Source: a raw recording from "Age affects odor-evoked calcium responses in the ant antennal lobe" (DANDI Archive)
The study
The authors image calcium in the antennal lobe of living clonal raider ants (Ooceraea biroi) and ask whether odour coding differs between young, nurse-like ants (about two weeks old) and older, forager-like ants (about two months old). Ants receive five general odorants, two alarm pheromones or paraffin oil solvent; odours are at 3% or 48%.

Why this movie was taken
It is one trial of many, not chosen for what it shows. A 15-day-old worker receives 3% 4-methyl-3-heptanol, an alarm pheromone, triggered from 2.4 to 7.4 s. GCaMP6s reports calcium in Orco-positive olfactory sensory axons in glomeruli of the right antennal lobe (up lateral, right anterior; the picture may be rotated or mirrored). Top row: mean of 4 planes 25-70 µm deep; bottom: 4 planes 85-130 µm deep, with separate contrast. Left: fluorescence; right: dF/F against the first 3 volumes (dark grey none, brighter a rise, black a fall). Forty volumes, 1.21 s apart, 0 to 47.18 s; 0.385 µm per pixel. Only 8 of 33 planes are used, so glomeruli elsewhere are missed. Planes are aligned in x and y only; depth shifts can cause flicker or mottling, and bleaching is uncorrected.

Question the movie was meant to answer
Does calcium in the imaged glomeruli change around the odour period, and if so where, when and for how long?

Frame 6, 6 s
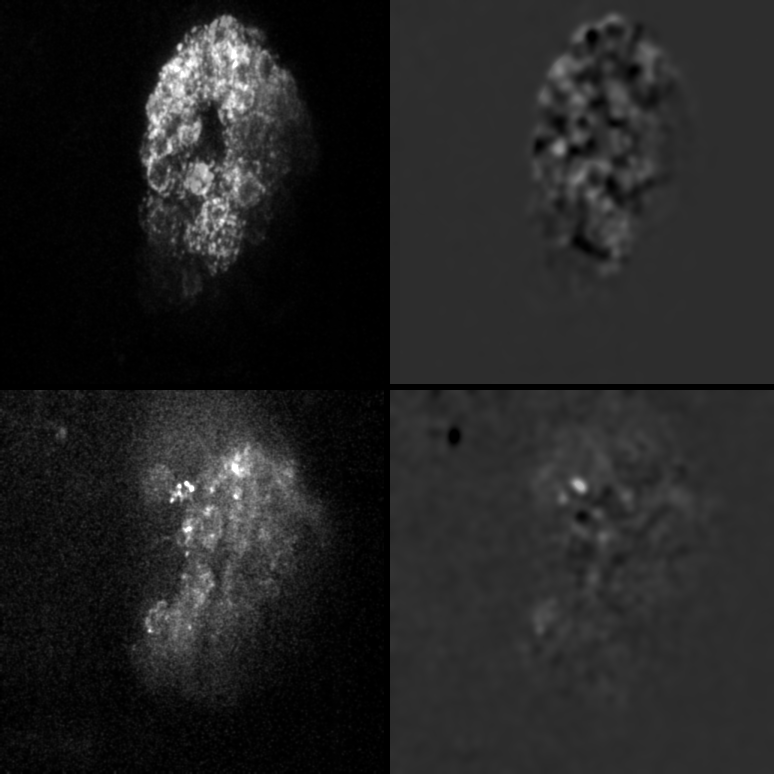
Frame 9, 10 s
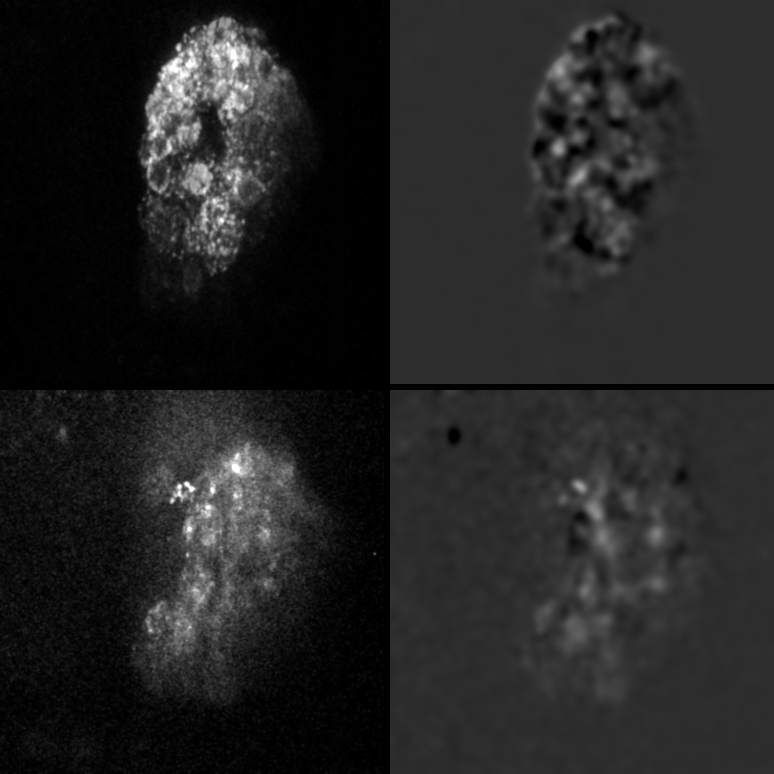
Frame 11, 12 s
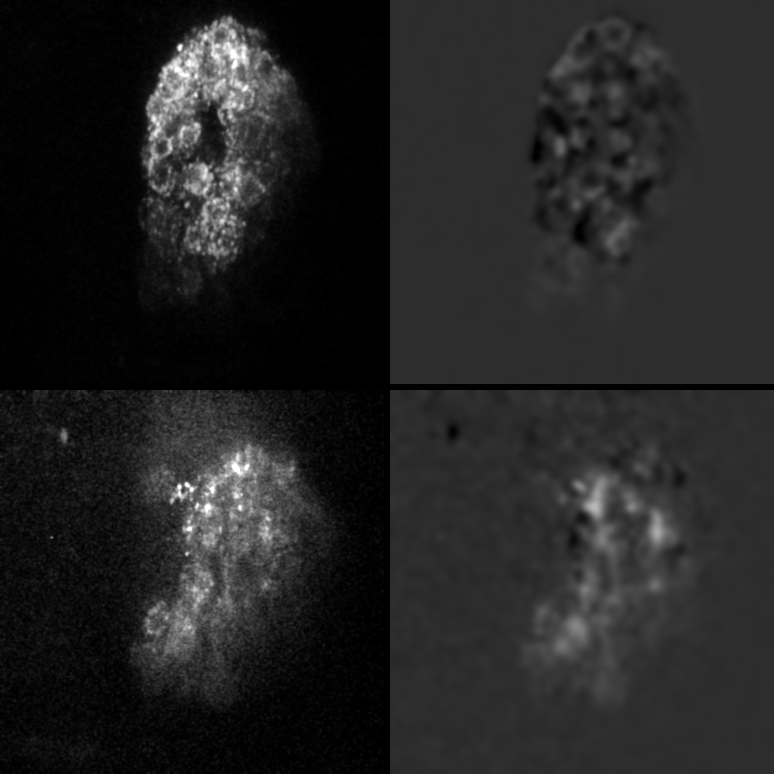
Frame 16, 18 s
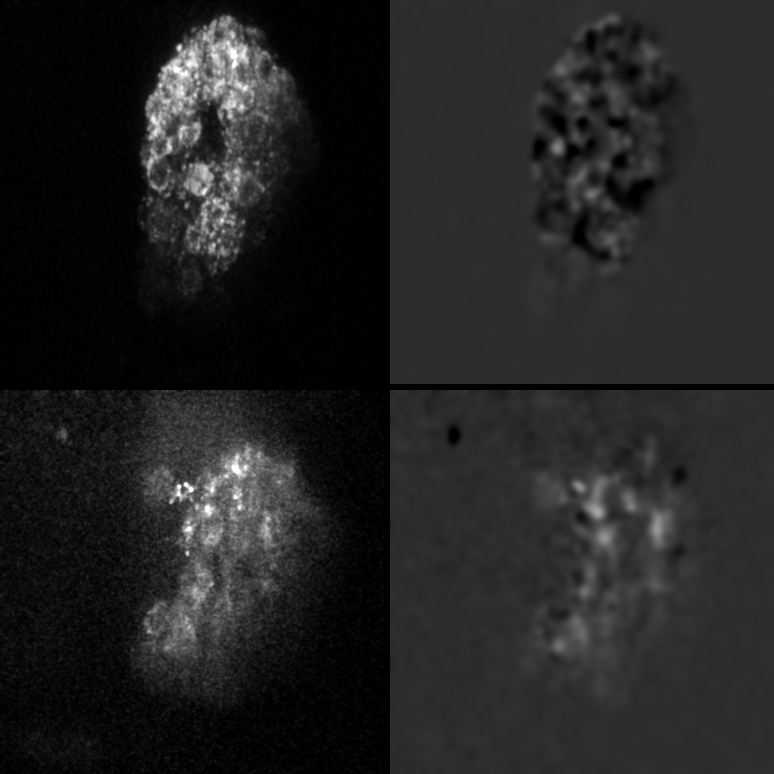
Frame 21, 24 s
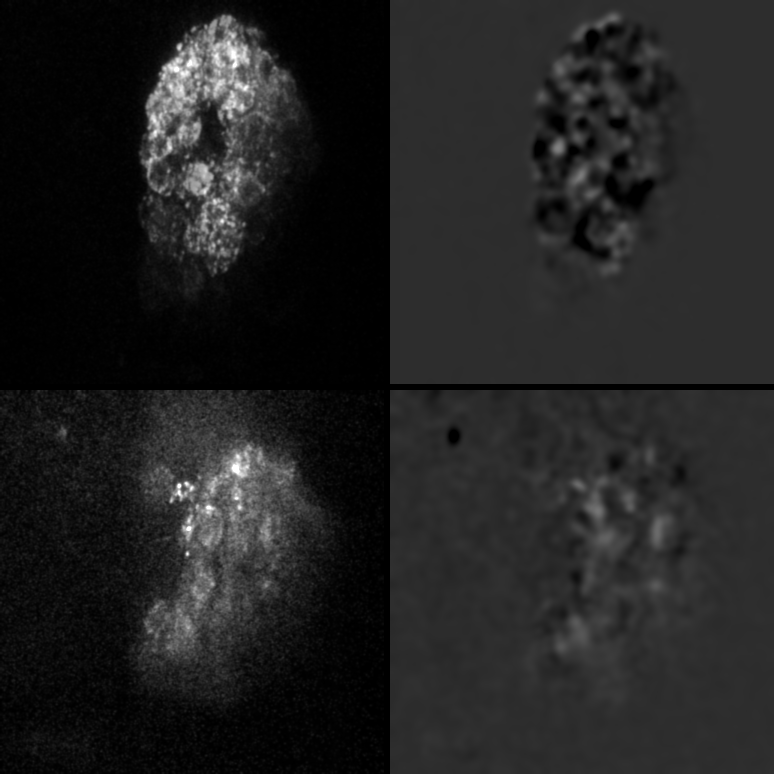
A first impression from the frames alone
A glomerulus dim at rest rises as a whole after the alarm pheromone and takes about 20 s to recover. Seen: the dF/F rise is broad and uniform, unlike the side-by-side rises and falls elsewhere. It starts near 6 s, peaks at 12-13 s, and is near baseline by 28-29 s. The rise continues when the shallow mottling eases at 7 and 12 s. My earlier notes also record it in a second pheromone trial and not with propionic acid. Established: sensory axons sharing a receptor usually converge on one glomerulus. Inference: this may be a low-baseline input channel for the alarm signal, active at only 3% odour.

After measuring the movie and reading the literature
Dim spot answers the ant alarm scent
In a young ant's smell centre, one faint-looking spot brightened by about three quarters after a weak puff of alarm scent and faded over roughly 20 seconds, in two of two trials of that ant and at a matching place in a second ant, but not in its one propionic acid trial.

Two tests that could overturn this could not be run: depth registration over all 33 planes, and a solvent trial.

The first reader saw a dim, compact glomerulus at the medial end of the deep lobe brighten after the alarm pheromone 4-methyl-3-heptanol and recover over about 20 s. The best match is a faint tip at the lower edge of the deep panel.

The rise is there. In raw units the spot is +17% at 6 s, peaks at +76% at 13 s and is near zero at about 28 s. It averages +58% at frames 9-13, where 300 similar dim regions reach at most 42% and its neighbours 4-15%. The patch is about 15 µm across. At least two brighter places rise by 50-68% in the same trial, so it is one of several responders.

A compact rise is clear in 3 of 4 trials with this odour, from 2 of 3 ants. The second trial of the same ant gives +96% and another ant +78%, though that ant moves strongly during the rise and recovers more slowly. In the third ant the whole lobe brightens. The one propionic acid trial in the same ant shows no rise. The 48% isopropanol movie lights everything, this place included, so no selectivity can be claimed.

Depth motion is the serious rival, and mottling starts with the rise. But late frames that are about as mismatched as those at the peak show no rise: -19% in main and -7% in the repeat. In the second ant the spot is still 45% above its neighbours after most of the motion has passed. A regression on the mottling did not decide. Calcium is therefore inferred, and likely.

'Dim at rest' may come from the display: each panel averages four planes 15 µm apart, and the shallow panel brightens at the same place, so the glomerulus may lie between the planes used. A low-baseline alarm channel is not shown.

The nearest known work is the source paper, which I opened. It reports that alarm pheromones activate few glomeruli and follows six of them in young and old ants, with maps and time courses at 48% in Figure 3 by its caption. This spot is most likely one of the six; its silence to propionic acid argues against G4. I could not see the figure to match it. What remains is a genuine response, of the kind the study was made to measure.

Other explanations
1) Depth motion bringing a brighter structure into the planes: about 10%. For: mottling starts with the rise; no depth correction. Against: equal mismatch later gives no rise (2 of 2 trials of this ant), and in the second ant the rise outlasts most of the motion.

2) The glomerulus lies between sampled planes or mainly above the deep panel, so it only looks dim: about 40%, compatible with the best explanation. For: the shallow panel rises at the same xy. It removes 'dim at rest', not the response.

3) Solvent, airflow or mechanical response: about 5%, untested directly. Against: none with propionic acid in the same carrier (1 of 1), and the paper says each ant had a constant baseline to paraffin oil before recording.

4) Bleaching or drift: explains the late fall below baseline, not the rise.

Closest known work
PMC11265976 (opened): nearest, and the source of these data. Same: odour, young ants, sparse reliable glomerular responses with time courses. Differs: captions give 48%, here 3%; identity of this spot not established. What is left as new: nothing secure, only the description of this spot in these trials.
PMC9941220 (not opened; abstract): identifies this ant's alarm pheromone and the behaviour.
PMC2841603 (not opened; abstract): calcium imaging of aliphatic odours in Camponotus fellah.
PMC13733831 (opened; only about 2,000 characters available): spontaneous activity in developing ant olfactory neurons; no match for alarm, panic or heptano.
Reference 18 of the source (defines PGa and PGb) was searched for by title and not found.

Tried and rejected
A second candidate for the reader's description, the brighter site at (187,243), also rises in both same-ant alarm trials (+50%) and falls with propionic acid, but starts later (about 8.5 s in main) and is not dim, so the tip was preferred. Regression on shallow mottling components did not decide. The tip in rec_16041556 and rec_16042678 could not be separated from lobe-wide rises. Depth registration is impossible from two projections.

